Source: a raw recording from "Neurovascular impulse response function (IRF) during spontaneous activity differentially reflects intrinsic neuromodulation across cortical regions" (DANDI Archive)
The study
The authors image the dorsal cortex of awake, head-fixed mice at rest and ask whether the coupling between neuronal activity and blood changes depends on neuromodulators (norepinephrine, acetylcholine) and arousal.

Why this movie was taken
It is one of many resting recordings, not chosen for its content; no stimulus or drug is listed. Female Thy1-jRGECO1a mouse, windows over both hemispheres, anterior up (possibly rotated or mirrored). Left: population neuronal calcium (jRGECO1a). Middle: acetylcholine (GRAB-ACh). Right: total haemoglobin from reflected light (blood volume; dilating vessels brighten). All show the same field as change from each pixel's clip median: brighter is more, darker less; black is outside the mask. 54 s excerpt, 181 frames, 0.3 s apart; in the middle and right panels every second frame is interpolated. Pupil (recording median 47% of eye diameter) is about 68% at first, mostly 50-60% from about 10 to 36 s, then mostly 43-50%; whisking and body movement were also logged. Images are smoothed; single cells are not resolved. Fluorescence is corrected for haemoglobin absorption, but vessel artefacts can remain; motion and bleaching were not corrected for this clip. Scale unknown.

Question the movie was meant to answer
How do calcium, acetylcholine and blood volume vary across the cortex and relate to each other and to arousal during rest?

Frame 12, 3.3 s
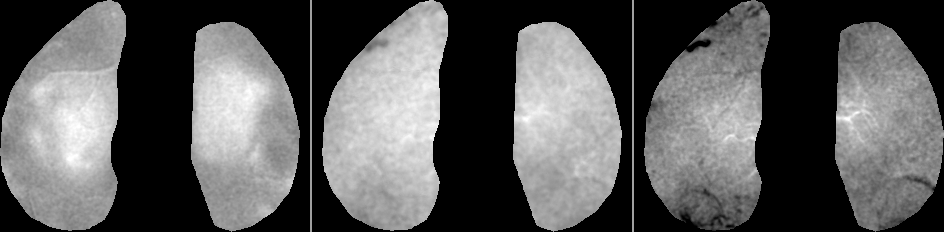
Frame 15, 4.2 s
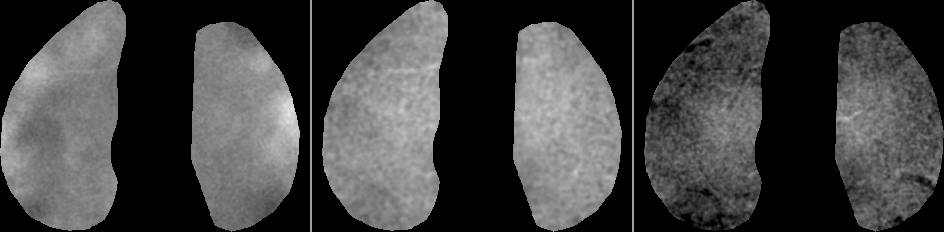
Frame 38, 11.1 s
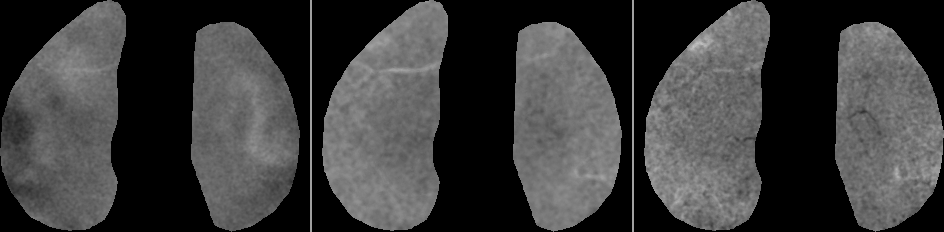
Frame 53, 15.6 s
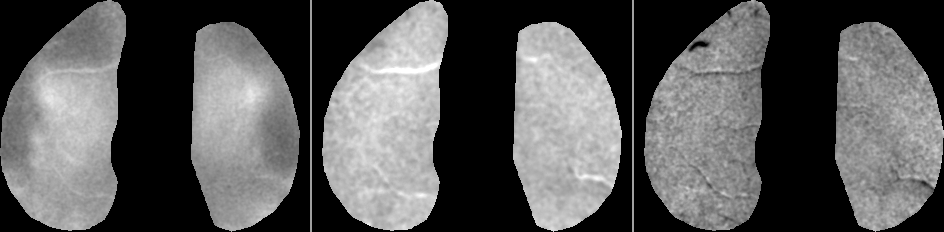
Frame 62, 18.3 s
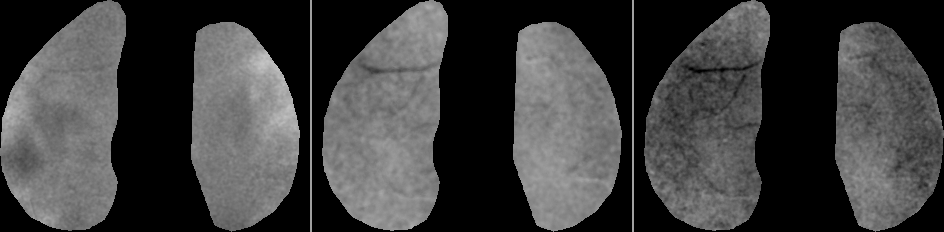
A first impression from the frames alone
Central firing is followed by central filling while anterior and lateral cortex empties. Frames: after central calcium bursts, medial tissue and medial vessels become relatively full (29.1-30.0, 47.7-49.8 s) while anterior and lateral tissue darkens, then all tissue empties (30.6, 50.7 s). The notes report that the central-minus-lateral haemoglobin difference follows central calcium (r 0.76 at 1.2 s), although single bursts look poorly coupled. Knowledge: local activity dilates arterioles and norepinephrine can constrict them. Inference: each burst may carry a fast local dilation and a slower, broad constriction, so apparent coupling would depend on region and arousal even if local coupling were constant.

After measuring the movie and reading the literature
Aroused cortex: middle fills relative to front
In six resting clips from five mice, blood volume in the busy middle of the cortex rose relative to the front whenever the animal became more alert; the front clearly lost blood in only four clips (three mice) and the sides in only one mouse, and single bursts mainly gave a brief rise everywhere.

The first reader saw the middle of the cortex fill with blood after central firing while front and sides emptied, and proposed that each burst carries a fast local dilation plus a slower, broad constriction.

What would settle the cause could not be run: no norepinephrine sensor in this mouse, no blockade, no arteriole diameters. In the one norepinephrine clip the sensor did not improve prediction, and a constriction after each burst could not be told from shifted event times.

The regional contrast is real. In six of six clips from five mice, blood volume in the centre relative to the edges follows central calcium (main clip r 0.75 at 1.2 s). In the main clip it survives vessel exclusion, a motion proxy, uninterpolated frames and other region borders.

Emptying proper is narrower. When slow central calcium is high, frontal blood volume falls beyond chance in four of six clips (three of five mice), and lateral volume only in the two clips of this mouse. At 50.7 s, a named example, the centre is as empty as the sides and the front is fuller.

The time scale also differs from the proposal. Around single bursts, blood volume rises briefly in nearly every region and clip, slightly more in the centre. The later dip is no deeper at the edges and in no clip beats shifted events at p < 0.05. The opposition is mainly slow: detrended pupil follows centre-minus-front blood volume in six of six clips (r 0.63 to 0.84). Frontal calcium rises in those periods while frontal blood falls or stays flat, so weaker frontal firing is not the reason.

Prediction on held-out movies partly agrees. One shared local kernel serves the centre (R2 0.23) but not the sides (-0.09) or front (-0.16). Adding one global signal helps centre and front in five of five clips, but the sides in only three. For front and sides, the global signal alone does as well as local plus global, so a local term there is not shown.

The best reading is local positive coupling in the centre plus an arousal-linked negative influence that is strongest in the front and varies between mice. That the influence is norepinephrine, or even constriction, is inference; regionally different coupling and redistribution remain open.

Much of the idea is in print. The source abstract already combines calcium with norepinephrine and regional differences; the full paper could not be read. The nearest opened paper found running raises blood volume in limb cortex and lowers it slightly in frontal cortex despite more firing there (PMC6893036). What is left is a modest extension to rest, with calcium, pupil and blood measured together, in 54 s excerpts that hold few slow swings.

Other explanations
1. One local kernel everywhere: held-out r in anterior -0.19, -0.40, 0.13, 0.05, -0.22; does not serve the front in any of 5 clips. 5%.
2. Regionally different local coupling, no common signal: region-specific local kernels give 0.25/-0.04/0.13 against 0.29/0.06/0.23 with a global term, but regional and global calcium are strongly correlated (0.55-0.82) and the two are hard to separate. 30%.
3. Systemic or vasomotor oscillation tied to rhythmic bursts: bursts come every few seconds, so a mean dip at 2.1 s can arise from their spacing; the shifted-event test fits this. 60% for the fast dip, 5% for the slow contrast.
4. Blood redistribution or drainage from edge to centre: untestable without flow or diameters. 15% contribution.
5. Motion or vessel edge: main clip intact after both controls; other6 anterior weakens (-0.57 to -0.30, difference 0.56 to 0.41). 5%.
6. Calcium correction leaking haemoglobin: would give same-time, same-pixel relations; here delayed and of opposite sign elsewhere. 5%. GRAB-ACh shows vessel patterns and was not used.
7. Reflectance-to-haemoglobin conversion with one path length, or uneven depth sensitivity: could scale regions, not reverse signs. Low.

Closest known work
PMC6893036 (opened), nearest: locomotion raises neural activity in both regions; blood volume rises in fore/hindlimb cortex and falls slightly in frontal cortex. Same: regional opposition despite frontal activity. Differs: aligned to running, separate electrophysiology, no simultaneous calcium map or pupil. Left as new: the same contrast at rest, following pupil and calcium.
Source abstract (record opened): same data and the same calcium-plus-NE idea; no regional sign map in the abstract.
PMC12516802 (opened), review: NE directs blood to active regions by constriction elsewhere; centre-surround effect; it cites PMC3519408 (tried, not in the open collection). Differs: sensory-evoked or lesion work.
PMC11792086 (opened): resting coupling differs by region, motor cortex with less HbO influx; no negative frontal response or arousal in the passages read.
PMC10592480 (opened): resting correlations change with arousal, strongest in anterior lateral frontal cortex; haemodynamics follow; no frontal emptying in the passages read.
PMC11931294 (abstract only): locomotion and an early remote decrease in large veins; other compartment.

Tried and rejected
A fast up-then-down transient at each burst: the rise stands, the dip was dropped after the shifted-event test. Pupil as a predictor in the tile model: no gain. NE as a predictor: worse. Lateral-led bursts (n = 23, chosen for low central calcium): centre -0.28 uM at 0.6 s, lateral 0.40 and anterior 0.60 uM at 2.1 s; no matched null, not used as proof.
Could processing have made it? Median subtraction sets zero per pixel, so 'emptying' is relative to the clip; it cannot create a correlation. Interpolation: no, real frames agree. Region averaging: four definitions agree on the contrast; the small other2 anterior value changes sign (-0.15 to +0.08). Low-pass filtering inflates r: shifts were filtered identically. Excerpting: 54 s of a 10-15 min recording holds only a few slow swings, so this cannot be excluded for effect size; other3's lateral contrast is marginal (tertile p 0.06). Shift nulls on slow signals have few independent values. Masks are geometric, not atlas areas. Wide-field HbT cannot separate arteriole constriction from venous volume. No blockade or mutant-sensor recording was on offer; moving bouts were not excluded, and body movement was logged in these clips.

